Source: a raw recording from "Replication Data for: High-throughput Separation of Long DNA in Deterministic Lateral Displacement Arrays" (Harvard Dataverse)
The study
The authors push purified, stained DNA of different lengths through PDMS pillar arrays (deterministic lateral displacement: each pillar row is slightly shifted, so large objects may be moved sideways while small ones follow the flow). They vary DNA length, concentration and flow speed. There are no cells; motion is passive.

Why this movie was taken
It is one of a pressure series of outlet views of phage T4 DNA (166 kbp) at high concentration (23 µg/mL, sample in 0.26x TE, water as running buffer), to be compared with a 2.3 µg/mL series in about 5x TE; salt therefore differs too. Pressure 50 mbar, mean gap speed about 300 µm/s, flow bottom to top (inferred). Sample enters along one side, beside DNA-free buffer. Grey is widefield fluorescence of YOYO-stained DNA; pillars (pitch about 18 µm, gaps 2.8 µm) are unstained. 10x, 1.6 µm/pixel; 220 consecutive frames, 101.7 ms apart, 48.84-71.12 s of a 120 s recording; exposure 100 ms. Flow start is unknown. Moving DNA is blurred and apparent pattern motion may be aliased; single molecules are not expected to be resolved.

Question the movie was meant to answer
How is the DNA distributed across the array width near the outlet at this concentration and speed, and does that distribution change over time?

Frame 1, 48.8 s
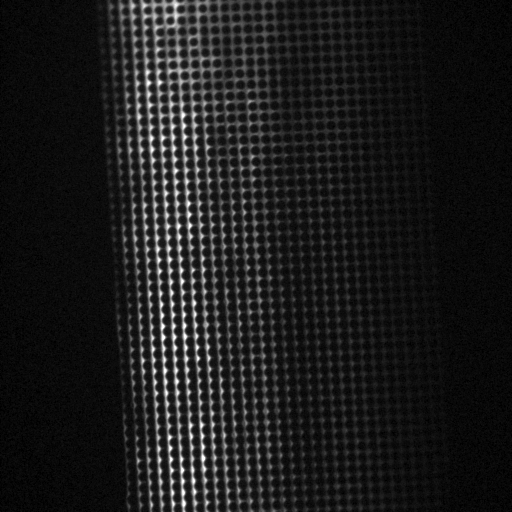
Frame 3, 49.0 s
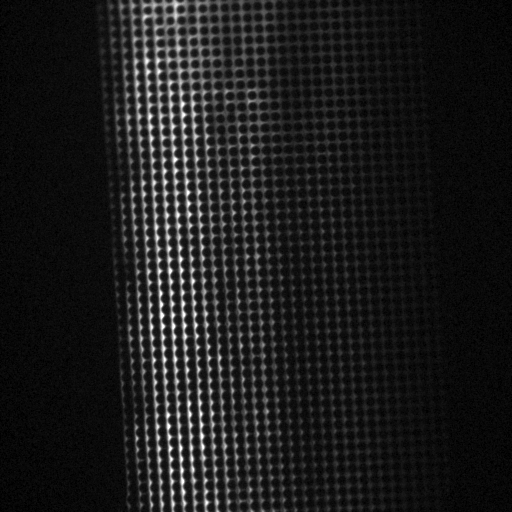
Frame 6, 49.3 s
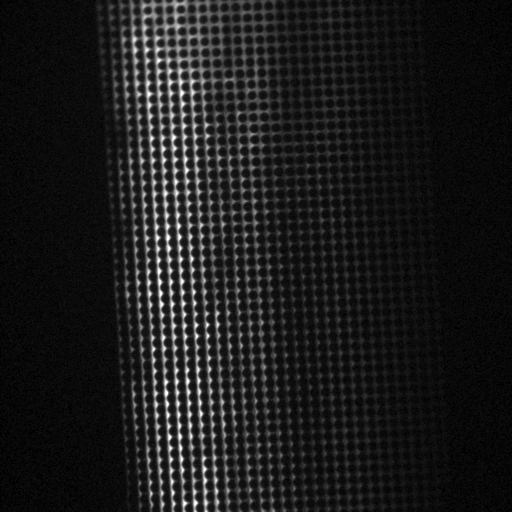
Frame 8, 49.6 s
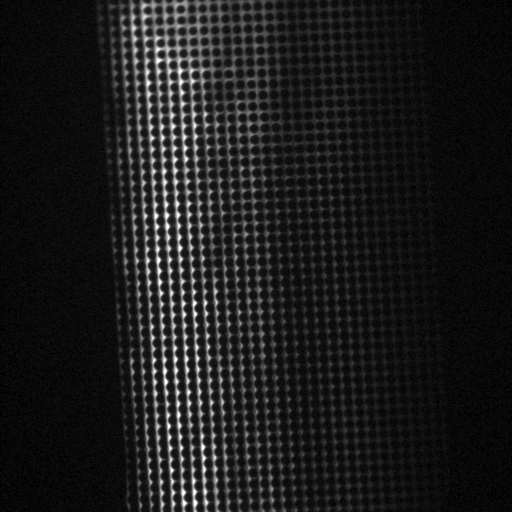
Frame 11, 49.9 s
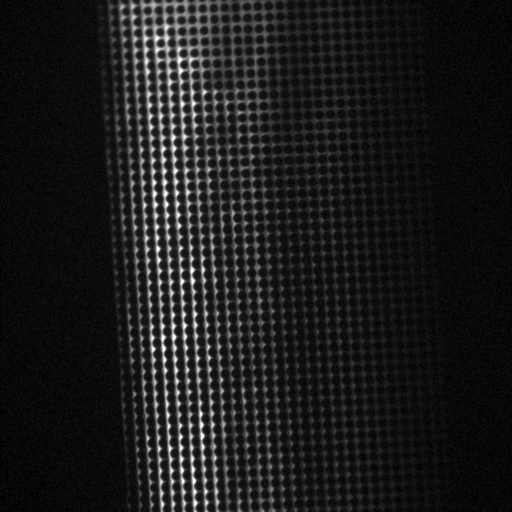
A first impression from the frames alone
DNA-rich segments have abrupt leading edges that line up across several lanes, sometimes with cross-lane bridges at the front. Seen: many dense segments begin abruptly at their downstream end, almost level across several lanes, and the 60.8-61.6 s front stays compact while advancing about seven rows. At 67.9 and 70.4 s DNA also fills the cross-spaces between lanes at such a front. Trailing ends look more gradual by eye; this was not measured. Established: if denser DNA simply moved more slowly, as in traffic, the upstream (rear) edge should steepen and the leading edge should spread. Inference: sharp leading edges would argue against simple slow-when-dense transport and for a coupled front, such as coils in adjacent lanes sharing elastic stress, or for a supply that switches on sharply.

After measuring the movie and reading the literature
Dense DNA bands: more sharp fronts than backs
In one recording of crowded DNA flowing through a forest of tiny pillars, strong density steps occur about twice as often at the front of dense bands as at the back, and neighbouring lanes carry both kinds of step roughly side by side; where this comes from could not be settled.

T4 DNA at 23 ug/mL moves through this array as lanes of denser and thinner solution. The first reader saw dense stretches beginning abruptly at their downstream end, lined up across lanes. I resampled the single movie onto the pillar lattice and measured both.

The limits first. The reader's key test, whether fronts sharpen or spread with distance, gave no clear answer: 87 of 153 leading-edge tracks were stronger later than earlier (+0.13±0.09), against 59 of 114 trailing (+0.05±0.08), and the two halves of the movie disagree. Skew shows no trend across the field. There is no inlet movie and no replicate.

The asymmetry itself is real but modest. Density steps along the flow are skewed towards drops (-0.37±0.03 over one row) in 8 of 8 core lanes and 9 of 10 time blocks. Strong drops outnumber strong rises 1.7 to 2.4 times, depending on normalisation. The typical edge has similar width at both ends, near the two-row resolution limit. Neighbouring lanes are correlated (about 0.4), slightly tilted, and trailing edges align nearly as well as leading ones. Bridges occur but show no average excess at the front row.

None of four contrast movies shows this: dilute DNA has no such skew and almost no lane coupling; concentrated DNA at 10 mbar has no skew and weak coupling, even after averaging to imitate the faster movie's blur. Texture there is shorter, and salt differs between the concentration series. Camera persistence and gamma are excluded; blur and depth projection are linear and would not by themselves create opposite asymmetry in bright bands and dark gaps.

On meaning: simple slow-when-dense traffic would steepen rears, and pattern speed does fall slightly with density, so it does not explain sharper fronts. Lanes move at different speeds, yet in the four pairs where passive shear should be largest, the lag between lanes did not change as predicted, one only at about 2 sigma. That favours coupling between lanes or continual re-formation, but coupling applies to both edge types and does not explain front sharpness. Elastic stress was not measured. An upstream or inlet origin of the asymmetric bands remains open.

The source reports concentration pulses at mm/s and calls the concentrated stream stable at 53 and 630 um/s. Follow-ups describe coupled DNA waves at higher speed; one attributes low-speed stripes to sample fluctuations plus inlet focusing. I found no front/rear asymmetry measurement, but the group's first wave paper was unavailable. I read this as a weak, slow case of a known wave family.

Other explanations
1. Supply or upstream origin of the asymmetric bands (30%): pulses made at the inlet or far upstream, carried into view. For: no clear steepening in view and no trend of skew with row; PMC10893274 attributes low-speed stripes to sample fluctuations plus inlet viscoelastic focusing. Against: purely passive carrying would shear lanes apart, which is not seen in 4 of 4 testable pairs. Not testable here: no inlet movie among those offered.
2. Linear velocity-profile dispersion, depth projection or slow release from stagnant pockets (10%). For: gives sharp fronts and long tails without interactions. Against: a linear kernel on bright/dark-symmetric input makes dark gaps mirror images of bright bands; here they have opposite asymmetry with one-point skew about 0. Not excluded if the supply itself is skewed.
3. Slow-when-dense traffic wave (5%). Predicts sharp rears; the opposite is seen.
4. Imaging artefact (5%): see artefact tests. Widefield depth projection and 100 ms blur limit resolution, but are linear and symmetric along the flow.
5. Outlet deceleration: real in the top third (0.89 v 1.1 rows/frame), but the skew is present upstream of it and weakest at the top (-0.08).
6. Salt, which differs along with concentration, cannot be separated.

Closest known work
Nearest opened: PMC9611613 (same recordings) and PMC10893274.
PMC9611613 (opened): concentration pulses along the stream at mm/s; no edge asymmetry found, not at this speed.
PMC10893274 (opened in part): device-scale DNA waves in quadratic arrays, no lateral coupling in sparse arrays; low-speed stripes most likely sample fluctuations plus inlet viscoelastic focusing. Same: coupled lanes in a dense square array. Differs: high-speed waves; no front/rear sharpness in the passages read.
PMC10603618 (opened in part): lambda DNA at 400 ug/mL, triangular pillars, waves above De about 100-230, 'fairly abrupt accumulation of DNA' in vortices in one flow direction. Nearest mention of an abrupt front; differs in being local accumulation at mm/s.
PMC5430809 (search only): elastic turbulence in entangled DNA in a rheometer. PMC6368571 (search only): elastic waves between two obstacles.
The group's first wave paper (ref 11 of PMC10893274, ref 19 of PMC10603618) was not found and not read; it may show wave-front shape.
Left as new: a measured front/rear asymmetry, and inter-lane lag that does not shear, at about 0.3 mm/s, in one movie.

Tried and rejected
Self-steepening of fronts: event-weighted +0.31±0.12 fell to +0.13±0.09 per track, with opposite signs in the two halves. Skew trend across the field: none monotone. Gamma as cause of skew: inverted, skew persists. Camera or codec persistence: none. Blur as cause of skew or coupling: 5-frame averaging of the 10 mbar movie does not create it. Denser-is-faster steepening: speed falls slightly with density. Bridges as a general front marker: no mean excess at the front row. Alignment special to leading edges: trailing edges align nearly as well. Levelling of fronts as a rule: spread falls towards selected events for both edge types and rises afterwards, largely selection. Passive-shear test in lane pairs 12-13, 13-14 and 14-15: predicted change under 0.4 row, too small to be informative.

